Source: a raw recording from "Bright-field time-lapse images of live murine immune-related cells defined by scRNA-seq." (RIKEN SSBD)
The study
The depositors filmed single live mouse cells in bright field, then isolated each with an automated cell picker and profiled it by single-cell RNA sequencing, which gave its type. One set covers three cell lines (T cell, leukemia, hematopoietic progenitor), apparently imaged as a mixture (inferred from the file name); another covers primary blood mononuclear cells.

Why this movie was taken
It is one of many recordings pairing a cell's label-free appearance with its sequenced type, and was not chosen for any event. This cell was typed as the hematopoietic progenitor line. Greyscale transmitted light, Nikon Ti2-E inverted microscope, 20x objective, one focal plane; no fluorescent marker, and brightness is optical contrast that depends on focus. 30 frames, 1 min apart, 0 to 29 min. The field is a 32 x 32 µm crop, enlarged 4x from 100 x 100 px (0.08 µm per pixel as shown), with fixed contrast and no frames dropped or averaged. The crop appears re-centred on the cell (inferred), so travel cannot be read. No treatment, stimulus or control is recorded; medium, temperature and substrate are unknown.

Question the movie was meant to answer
What do the shape, size, outline and internal texture of this cell look like in bright field, and do they change over 29 min?

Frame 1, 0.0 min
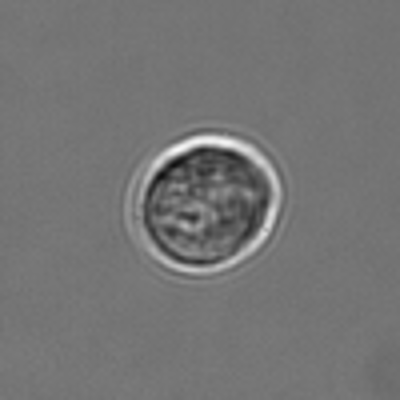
This is a single mouse hematopoietic progenitor-line cell, an immature blood cell type that generally grows in suspension, dividing and keeping the capacity to mature. Beneath its plasma membrane, a cortex of actin and myosin sets surface tension. A cell with little adhesion is pulled toward a sphere, while local changes in cortical tension or actin assembly push out bulges, blebs or protrusions. In cells of this kind a large nucleus usually fills much of the volume, with mitochondria, vesicles and granules packed into the thin surrounding cytoplasm. With no stimulus recorded, the movie probes baseline behaviour: whether shape, size and interior hold steady over 29 min before the cell's RNA is read.

At the start the cell is rounded and apparently intact, about 10 µm across, with a continuous, sharply refracting edge and no blebs or extended protrusions. It is not a perfect sphere: one side bulges gently beside a flatter stretch of edge, so cortical tension or contact with the substrate may be slightly uneven. The mottled interior probably combines organelles and nuclear texture, but no nuclear boundary or condensed chromosomes can be identified, so cell-cycle stage is open. The faint outer arc along the opposite side could be a thin membrane margin, but diffraction explains it equally well.

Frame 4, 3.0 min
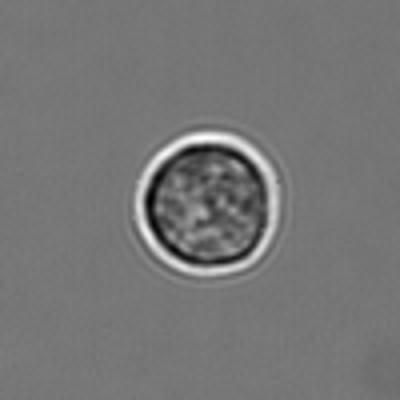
The progenitor is continually remodelling its surface, with small local shape changes that come and go within a minute or two while its diameter stays about 10 µm. The first bulge softens by 1 min. At 2 min a low shoulder stands out beside a shallow dent and the far end tapers, and by 3 min the cell is close to circular.

This speed fits an actomyosin cortex whose tension varies from place to place: weaker patches yield to internal pressure, then contraction evens the outline. No true bleb or sustained protrusion forms, so this is not committed polarization or crawling. A loosely held cell that turns would also present different profiles. The coarse interior pattern carries over from 0 to 2 min if the cell turns counterclockwise by roughly 10° each minute, so a small turn probably contributes. By 3 min the match is lost, through a larger roll, internal movement or focus, and single organelles cannot be followed.

The stronger dark rim at 3 min may reflect rounding or a slight focus change. The faint outer arc is gone by 1 min, so it was no stable membrane margin.

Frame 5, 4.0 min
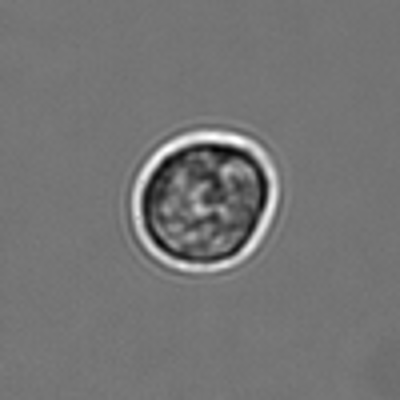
The progenitor has lost its near-circular outline within a minute, so the rounding at 3 min was a passing state rather than a settled one. It now bulges on one shoulder, with a flattened stretch of edge beside it, and is slightly drawn out along that axis. The diameter is still about 10 µm, which suggests redistribution of the same contents rather than swelling.

A local drop in cortical tension, with contraction nearby, would probably push cytoplasm into the shoulder this way. The edge there stays smooth, continuous and broadly curved, unlike a bleb, where membrane detaches from the cortex in a sharp hemisphere. Tilting of an already uneven cell remains an alternative.

Inside, a paler patch now lies beneath the bulge and a darker region sits near the centre, perhaps organelles or nucleus shifting with the shape. A pale central spot may persist from 3 min, which would argue weakly against a large roll, but one focal plane cannot settle this.

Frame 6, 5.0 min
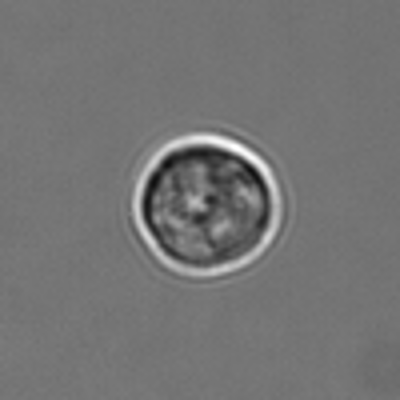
The progenitor turns in the plane of view and carries its shape asymmetry clockwise with it. The interior at 5 min resembles that at 4 min after a clockwise turn of about 35°, and hardly at all without one. The outline agrees: the broadest curve and the flattened stretch beside it both move clockwise by a similar or slightly larger angle. The diameter stays near 10 µm and the edge remains smooth, so no bleb, protrusion or net swelling accompanies the change.

Some reshaping goes with the turn, because the crest of the 4 min shoulder softens and the cell becomes less elongated, its length now about 1.06 times its width instead of 1.12. The cortex there has probably evened out its tension as cytoplasm returned to the cell body, though a small tilt would also shorten the profile.

The pale patch beneath the bulge moves with the edge, while a pale spot with a dark neighbour stays near the centre, as expected of a body turning about its middle. A progenitor that can turn this far in a minute is only loosely held, although nothing recorded here shows what drives it.

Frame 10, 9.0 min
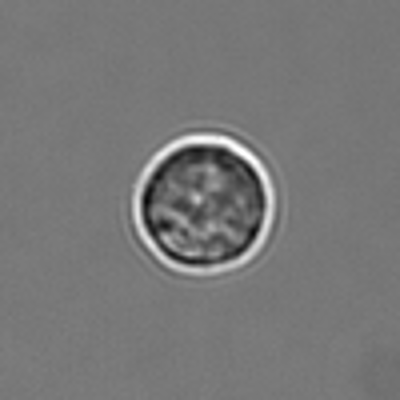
The progenitor holds one asymmetry for several minutes, then rounds up again. From 5 to 6 min it lengthens slightly toward the flank that was already broadest, and the neighbouring edge flattens. That blunt flank is still there at 8 min, with a second shallow flattening opposite. By 9 min the cell is nearly circular, leaving only a slight angle in the edge. Shape changes can therefore outlast the minute or two I gave earlier.

Cortical tension probably stayed lower at that flank until contraction evened out. Its fixed position argues against continued in-plane turning, though tilting could still hide it. The slightly smaller profile at 9 min could mean the cell became taller as it rounded, so it does not show volume loss.

The interior supports a cell that has almost stopped turning. Its coarse pattern of pale and dark regions, including a pale spot just off centre, stays recognisable from each minute to the next, with shifts of no more than about 10°. A large roll is therefore unlikely in these minutes, and the changes of outline are better read as reshaping. Finer detail still varies: dark bands cross the interior at 8 min and are largely gone by 9, so they were not a lasting partition.

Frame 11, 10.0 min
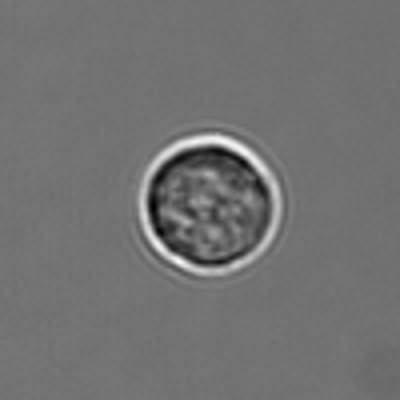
The progenitor stays close to round, but its cortex has not settled into an even shell. The slight angle left at 9 min has become a longer flattened facet, and on the opposite flank the edge now flattens too, with a very shallow dent. Diameter remains near 10 µm and no bleb or protrusion forms, so this is another small redistribution of the same contents. Slightly higher cortical tension on the two flanks could produce it, as could a small tilt of an uneven cell.

A pale oblique streak beside the dented flank, with a darker area beneath it, keeps roughly its place from 9 min. That argues against a large turn during this minute and favours local deformation, though the streak cannot be assigned to an organelle. The central pale spot has dimmed into a broader patch, so it is a less reliable landmark than I suggested; internal movement, or a small focus change, could account for that.

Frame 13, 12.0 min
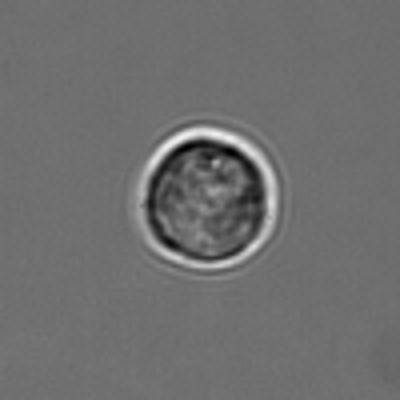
The progenitor evens out its outline and stays close to round for these two minutes, with only minor unevenness. By 11 min the facet and the dented flank of 10 min have largely filled out. By 12 min a blunt crest stands beside a gently flattened stretch, and the formerly dented flank is slightly flatter again, but length and width still differ by only about 3%. Diameter stays near 10 µm, with no bleb or protrusion. Flattening that returns in roughly the same place could mean the cortex there repeatedly contracts and relaxes, although a small tilt and return would look similar.

The interior changes more than the outline. From 10 to 11 min its coarse pattern still carries over, after a clockwise shift of only about 10°, even though the oblique streak has faded, so a large turn is unlikely in that minute. By 12 min the earlier pattern is barely recognisable. A pale area edged by a dark curved band at 11 min has blurred, and a small bright spot beside a dark one appears under the crest. The cell may have rolled out of the plane of view, which would show a different level of its contents, but the rim has softened too, so a focus change probably contributes. The spot could be a refractile granule or vesicle; new vesicle formation cannot be inferred.

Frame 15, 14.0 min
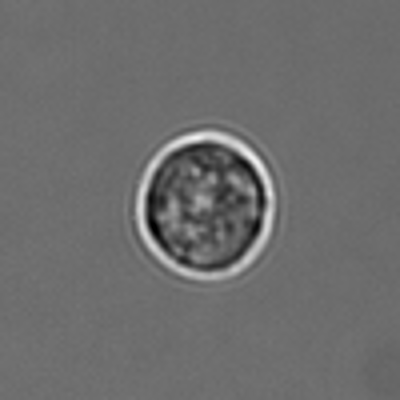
The progenitor lengthens slightly rather than rounding up, becoming a blunt oval along the axis through the crest seen at 12 min. At 13 min several flanks are flattened, making the outline faintly polygonal. By 14 min most corners have softened, but the cell is still about half a micrometre longer than at 12 min, with little change in width. The crest and the flattened stretch beside it persist throughout. Uneven cortical tension probably squeezes the flanks and lets cytoplasm move toward the ends, though tilt could also lengthen the profile. The slightly larger outline does not establish swelling, since the cell's height is unseen.

New facets on other flanks weaken my suggestion that the cortex contracts repeatedly in fixed places.

The bright spot under the crest is no longer recognisable by 13 min, so it was not a stable vesicle at that level. Pale streaks around a dark central spot then give way to coarse speckling, through organelle movement, cell tilt or focus. No division furrow or sustained protrusion accompanies the elongation.

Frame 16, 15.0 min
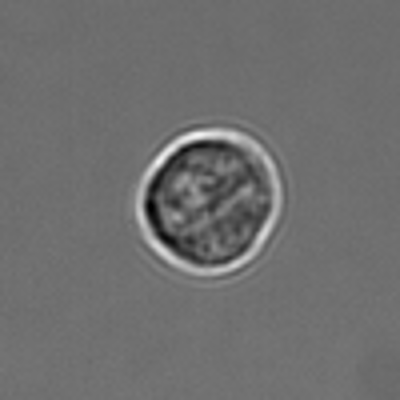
The progenitor redirects its elongation within a minute rather than rounding up. The 14 min oval ran lengthwise; now the longest dimension, still about 10.4 µm against a width of 9.6, runs obliquely through a broad bulge at one shoulder. The flank next to the bulge flattens with a barely concave stretch, and the opposite upper flank is straighter. The 14 min shape was therefore passing.

Contraction at the flattened flanks probably pushes cytoplasm into the shoulder. There the dark inner rim gives way to a paler, smooth margin, perhaps a thin cytoplasmic layer with few organelles. It is too broad and low to call a bleb. Because the rim stays strongly dark on the far side, tilt could produce the same asymmetry.

The coarse speckling is replaced by a straight pale streak bordered by a dark band, running obliquely across much of the interior. A nuclear fold or an aligned organelle boundary is possible, but earlier bands faded within a minute or so. The edge shows no indentation at the streak's ends, so nothing supports a division plane.

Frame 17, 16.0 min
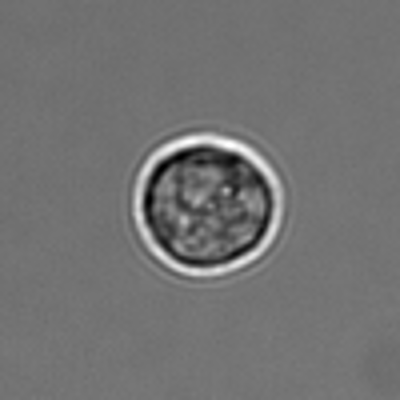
The progenitor's broad shoulder of 15 min is no longer in the same place a minute later, and the edge there is a straight facet meeting the next flank at a blunt corner. The lower flank on that side loses its slight concavity but stays flattened. The profile becomes a little broader than tall, still about 10 µm across, with no bleb or protrusion. The longest dimension is unchanged and now runs toward the side next to the old shoulder. Cortical contraction could have returned the shoulder's cytoplasm to the cell body and let it spread sideways. A clockwise turn of the whole cell could instead have carried the bulge to that side, and a tilt could hide it; the interior has changed too much to choose between these.

The dark inner rim now runs around the whole cell, so the pale margin I read as possible organelle-poor cytoplasm was short-lived, and tilt or focus may explain it as well.

The straight streak is gone too, which weakens a stable nuclear fold. In its place, a dark curved band partly encloses a paler area, with a compact bright spot beside a dark one nearby. The band could be part of a nuclear edge and the spot a refractile granule, but similar features at 11 and 12 min did not last.

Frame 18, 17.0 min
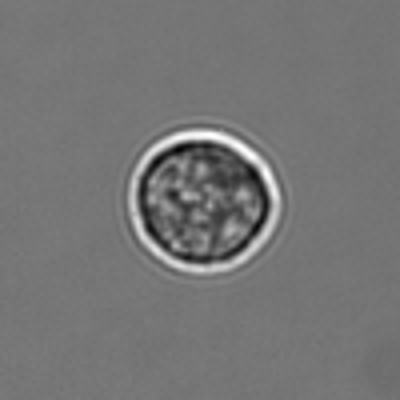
The progenitor keeps the flattened shoulder of 16 min and sharpens it: the facet dips very slightly inward before a blunt corner. The flank below the adjoining side is still flattened, so that side now tapers to a low, rounded point while the opposite half stays broadly curved. Contraction along both flanks probably squeezes cytoplasm into the cortex between them. The point keeps a dark inner rim and does not extend as a thin process, so it is neither a bleb nor evidence of polarization. Diameter stays near 10 µm, and tilt of an angular cell could give a similar profile.

The curved band and the bright spot beside it are both gone, replaced by coarse speckling, with a dark spot beside a pale patch and a short dark streak toward the lower edge. This weakens my suggestion of a nuclear edge and gives no support for a stable granule. The broader pattern of pale and dark regions nevertheless stays in place from 16 min, so the cell has barely turned in the plane of view. Local organelle movement, slight tilt or a focus change therefore explains the altered detail better than a turn.

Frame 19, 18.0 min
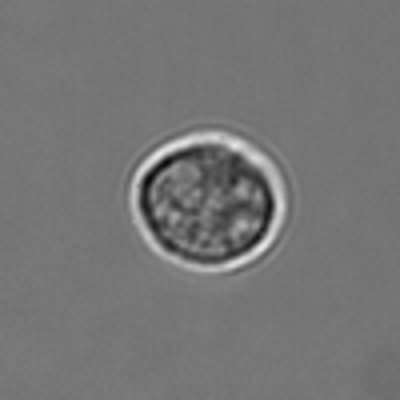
The progenitor is redistributing its contents again, becoming a blunt oval about 1 µm wider than it is tall. The flank opposite the angular shoulder flattens, so that end now has its own blunt corner, while the low point of 17 min broadens into a rounded end. Contraction along the upper flanks probably presses cytoplasm toward both ends; tilt could do the same. The size change is too small to show swelling.

The shoulder facet of 16 to 17 min keeps a small shallow indentation. Beneath it the dark rim thins and breaks up, and the bright edge dims, perhaps because the surface there slopes or folds slightly out of focus. It is one-sided, so it does not indicate a division furrow.

Two pale patches near the broadened end keep roughly their places from 17 min, and the coarse pattern as a whole carries over after a counterclockwise turn of only about 10°. That argues against a large roll and means the cell itself has lengthened. Finer features change more: the dark spot and lower streak are no longer recognisable, and a smoother pale area lies beneath the newly flattened flank, its identity unknown.

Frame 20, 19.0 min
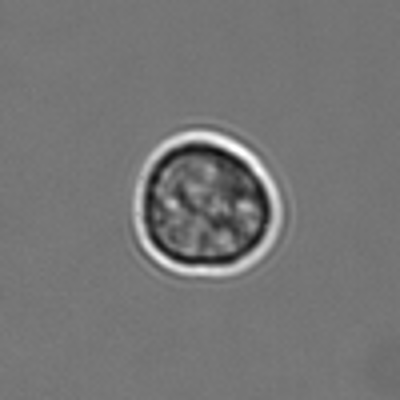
The progenitor turns clockwise by about 25° in the plane of view and shortens its oval slightly. Two pale patches along one side, a bright spot across the cell and the coarse interior pattern all shift together, and the long axis swings clockwise by a similar angle, from nearly crosswise to oblique. The cell now looks almost as tall as it is wide mainly for that reason. Its length falls by about 0.4 µm and its width gains about 0.25 µm, so some rounding is real. A loosely held cell turning as a body explains most of the change.

The turn does not account for everything. The lower end flattens with a very slight dent that has no counterpart at 18 min, probably through local contraction or contact with the substrate, although tilt could contribute. Diameter stays near 10 µm, with no bleb or protrusion.

The shoulder still looks faceted in the same view, as it has for about four minutes, but the cell has turned beneath it, so it may not be the same stretch of cortex throughout. Its small indentation has smoothed out, and the dark rim and bright edge are continuous there again, so the 18 min break was a brief fold, slope or focus effect rather than lasting surface damage. An oblique dark band now crosses part of the interior, but earlier bands were short-lived, and no paired furrow accompanies it.

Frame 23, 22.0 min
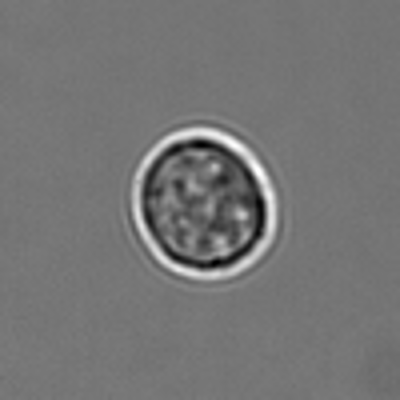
The progenitor keeps a modest oval while it rocks back and forth in the plane of view, then lengthens slightly. By 20 min the flattened lower end fills out, but the cell is not circular: its long axis, about 10.5 µm against 9.75, lies obliquely, which makes height and width look equal. A lower flank straightens at 21 min, and by 22 min that flank and the opposite shoulder are both long, gentle facets. The long axis is then about 0.3 µm longer than at 19 min and the cell slightly narrower, so contraction along the facing flanks may squeeze cytoplasm toward the two ends, though tilt could contribute. A small corner with a shallow dent at one side is not a bleb or a furrow.

The interior turns clockwise by about 10° at 20 min, counterclockwise by about 18° at 21 min, and probably clockwise by about 16° at 22 min, when the long axis swings steeper as well. These turns nearly cancel, which is why a bright patch inside the flank below the shoulder, and probably a second nearer the lower end, lie in similar places at 19 and 22 min. Alternating turns suggest a loosely held cell that is jostled at random rather than rolled steadily by flow.

The oblique band of 19 min is replaced by a curved one at 20 min that is gone by 21, so neither marked a stable partition.

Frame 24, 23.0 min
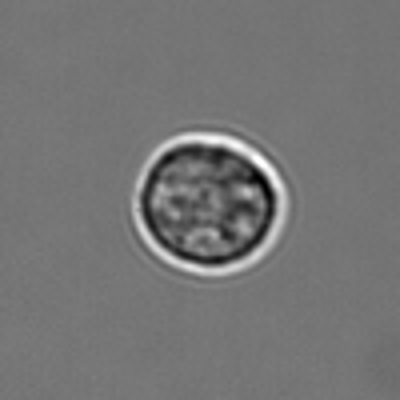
The progenitor turns counterclockwise by roughly 30° to 40° in the plane of view with hardly any change of shape. The bright patch inside the flank below the shoulder, its partner nearer the lower end, and the blunt corner nearby all shift together by about 30°, and the long axis swings by about 40°. The oval keeps the same length and width, about 10.8 by 9.6 µm, and looks tall at 22 min and wide at 23 min chiefly because of this turn. That shared movement points to a partial roll of a loosely held cell, now opposite in direction to the clockwise turn at 19 min. The similar places of those patches at 19 and 22 min therefore did not mean the cell was held against turning.

Little cortical work is needed to explain the change. The axis swings slightly farther than the interior, so a small reshaping or tilt may add to the turn. The shallow dent beside the corner has smoothed out, and no bleb, protrusion or furrow forms. A small pale arc appears near the lower end; it may be organelles or a membrane fold, but its identity is unknown.

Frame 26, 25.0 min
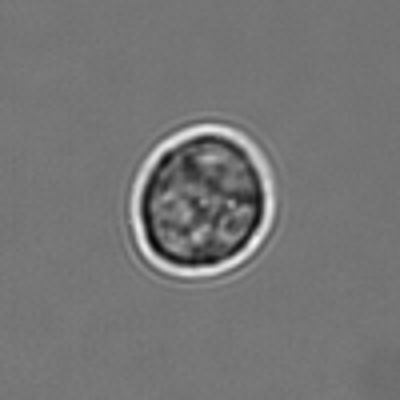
The progenitor pauses for a minute, then probably turns as a whole. Its wide oval, long shoulder facet and paired bright patches barely change from 23 to 24 min. By 25 min the long axis stands steeply, with nearly the same length and width. A counterclockwise turn of roughly 60 degrees in the plane of view would carry the shoulder facet to the flattened upper flank opposite, and the pale arc around a dark core from the lower end to a similar ring-like feature on the lower side. This continues the 23 min direction, so a loosely held cell rolling in steps, perhaps pushed by flow or stage motion, explains the reorientation more simply than cortical squeezing.

The match is incomplete: one of the paired bright patches has no clear counterpart, so tilt or internal movement must add to the turn. If the arc and the ring are the same structure, it has lasted two minutes, perhaps as a vesicle or organelle cluster. No bleb, protrusion or furrow forms.

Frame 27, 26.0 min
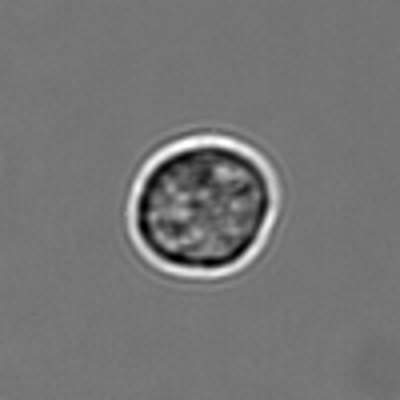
The progenitor turns back clockwise, by about 20° judged from its interior and nearly 40° judged from its long axis. The steep oval of 25 min becomes a broad one mainly because it has swung round: its length and width are almost unchanged, about 10.9 by 9.6 µm before and 10.9 by 9.7 µm after. A dark patch beside a bright one near the top shifts clockwise with the rest of the coarse interior pattern. The counterclockwise turning has therefore reversed rather than paused. Such reversals fit a loosely held cell turned at random, as thermal motion could do, better than one rolled steadily by flow.

The axis swings farther than the interior, so some reshaping or tilt is probably added. The lower right flank straightens into a facet ending in a blunt corner, and the lower edge gains a very shallow dent, perhaps through local contraction. Neither is a bleb, and the dent has no partner opposite, so it does not suggest a furrow.

The ring-like feature at 25 min is not recognisable here. A vesicle or organelle cluster could have dispersed or left the focal plane, and the stronger rim suggests that a focus change contributes.

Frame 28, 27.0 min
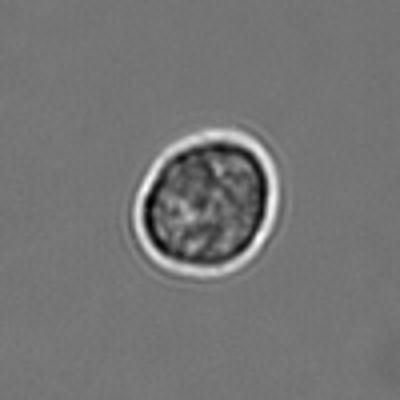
The progenitor narrows and probably turns counterclockwise again, ending as a blunt oval drawn out along the diagonal between its upper right and lower left ends. Its long axis swings by about 20°. The interior fits a similar angle, though this match is weak on its own. Turning alone cannot explain the outline, because the width falls by about 0.4 µm while the length stays at 10.9 µm.

The upper left flank, evenly curved at 26 min, has straightened into a long facet, while the lower right facet opposite it remains. Contraction across these facing flanks probably draws them together, as suggested at 22 min. The displaced cytoplasm may have gone into height, which is unseen, and tilt could also narrow the profile. The cell is still about 10 µm across, with no bleb or protrusion.

The bright patch near the top sits farther counterclockwise, as the turn would require. From the dark patch beside it a thin oblique band now reaches toward the right flank. Earlier bands were short-lived, and with no indentation where this one nears the edge, it does not suggest a division plane. The paler rim and lower interior contrast suggest that focus also changed.

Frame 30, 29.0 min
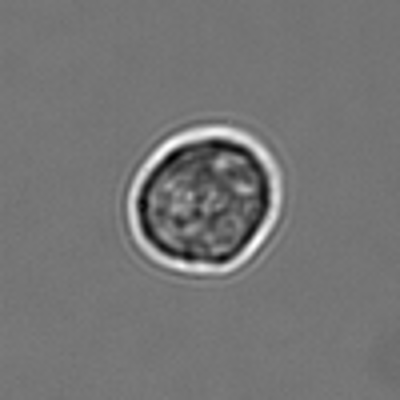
The progenitor ends the recording still remodelling its outline and still turning. At 28 min the upper right and upper left flanks are flattened, the latter most strongly, and the right side swells into a blunt shoulder with a thinner dark rim. By 29 min that shoulder is mostly drawn in and the cell is about 0.4 µm wider, while its length is maintained. The lower right facet is straighter, meeting a faintly dented lower edge at a blunt corner. Local cortical relaxation followed by contraction fits this, with tilt as the alternative. The interior meanwhile turns counterclockwise by about 15° and then clockwise by about 22°. The facet, corner and dent resemble those of 26 min, so that cortical region may flatten repeatedly, though turning makes its identity uncertain.

The oblique band of 27 min is broken up by 28 min, so it was no division plane. The interior at 29 min resembles that at 25 min after a small clockwise turn, and a faint ring lower down recalls the one seen then. It may be a structure that persists while it moves in and out of focus, but it cannot be identified.

Over 29 min the cell stays intact and about 10 µm across, without a true bleb, sustained protrusion or furrow. Its outline does drift a little: from 22 min on it remains oval, length exceeding width by at least 10%, whereas earlier it repeatedly returned to near-round. Texture depends too much on orientation and focus to reveal lasting internal change.

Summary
This hematopoietic progenitor-line cell stays rounded and intact while it turns in place and modestly reshapes its surface. In animal cells, myosin puts the actin cortex under tension, and uneven tension deforms the cell [PMC6080608]. That could flatten one flank and push cytoplasm toward another here, but neither cortex nor tension was measured and tilt could mimic it.

The cell starts with a gentle one-sided bulge, rounds up at 3 min, and turns clockwise by about 35° at 5 min. From 5 to 9 min its interior stays nearly in register while the outline lengthens and rounds up. It stays close to round until 12 min, becomes a blunt oval at 14 min and bulges at one shoulder at 15 min; from 12 to 16 min the interior cannot be followed. From 17 min it rocks back and forth: clockwise by about 25° at 19 min, counterclockwise by about 30° at 23 min and 65° at 25 min, then back by 20° or more at 26 min. The oval outline swings with the interior. Real reshaping continues too, as when the cell narrows at 27 min. No true bleb, sustained protrusion or division furrow forms.

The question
The movie answers partly. Outline is the clearest part: a smooth, continuous edge with shifting facets and blunt corners, near-round at 3, 9 and 12 min, a wide oval at 23 min, angular at 29 min. Length exceeds width by about 8% on average up to 21 min and by about 14% from 22 min, so the cell becomes a lasting, mild oval. Its mean diameter inside the bright edge is about 10 µm and rises by about 3%, from 9.9 µm in the first ten minutes to 10.1 µm in the last ten. Focus, flattening or swelling could explain this, so volume is unresolved. The interior is mottled. Its coarse pattern often survives from one minute to the next once the turn is allowed for (compare 5 to 9 and 17 to 20 min), so much of the apparent rearrangement is a change of view. Finer detail changes faster, and one focal plane cannot separate organelle movement from tilt or focus.

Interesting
First, the cell turns in place in both directions, typically by 10° to 30° a minute after 17 min. Interior pattern and outline give nearly the same angles from 19 to 26 min, so I am fairly sure of the turning. Flow, stage motion or active cell movement could drive it, but thermal motion may be enough: by my estimate a free 10 µm sphere in watery medium would turn by about 25° a minute about one axis. The smaller turns from 5 to 10 min could mean brief attachment. Comparing inert beads of the same size with cells on adhesive and non-adhesive surfaces would test this.

Second, the cortex forms facets, and the outline becomes more oval late on. I am fairly sure of the facets and moderately sure of the ovality; the cause is open. Because the cell turns, a facet seen in one place from 16 to 19 min, or again at 26 and 29 min, may not be the same cortex. Local contraction, substrate contact or a view along a different axis could explain both. Imaging labelled actin and myosin in 3D, with and without a myosin inhibitor such as para-nitroblebbistatin, would separate them.

Third, the profile looks slightly larger late on, with a darker rim. This could mean swelling, flattening or, quite probably, focus drift; confidence in a real size change is low. Quantitative phase imaging would track dry mass, while fluorescence exclusion or confocal stacks would measure volume.

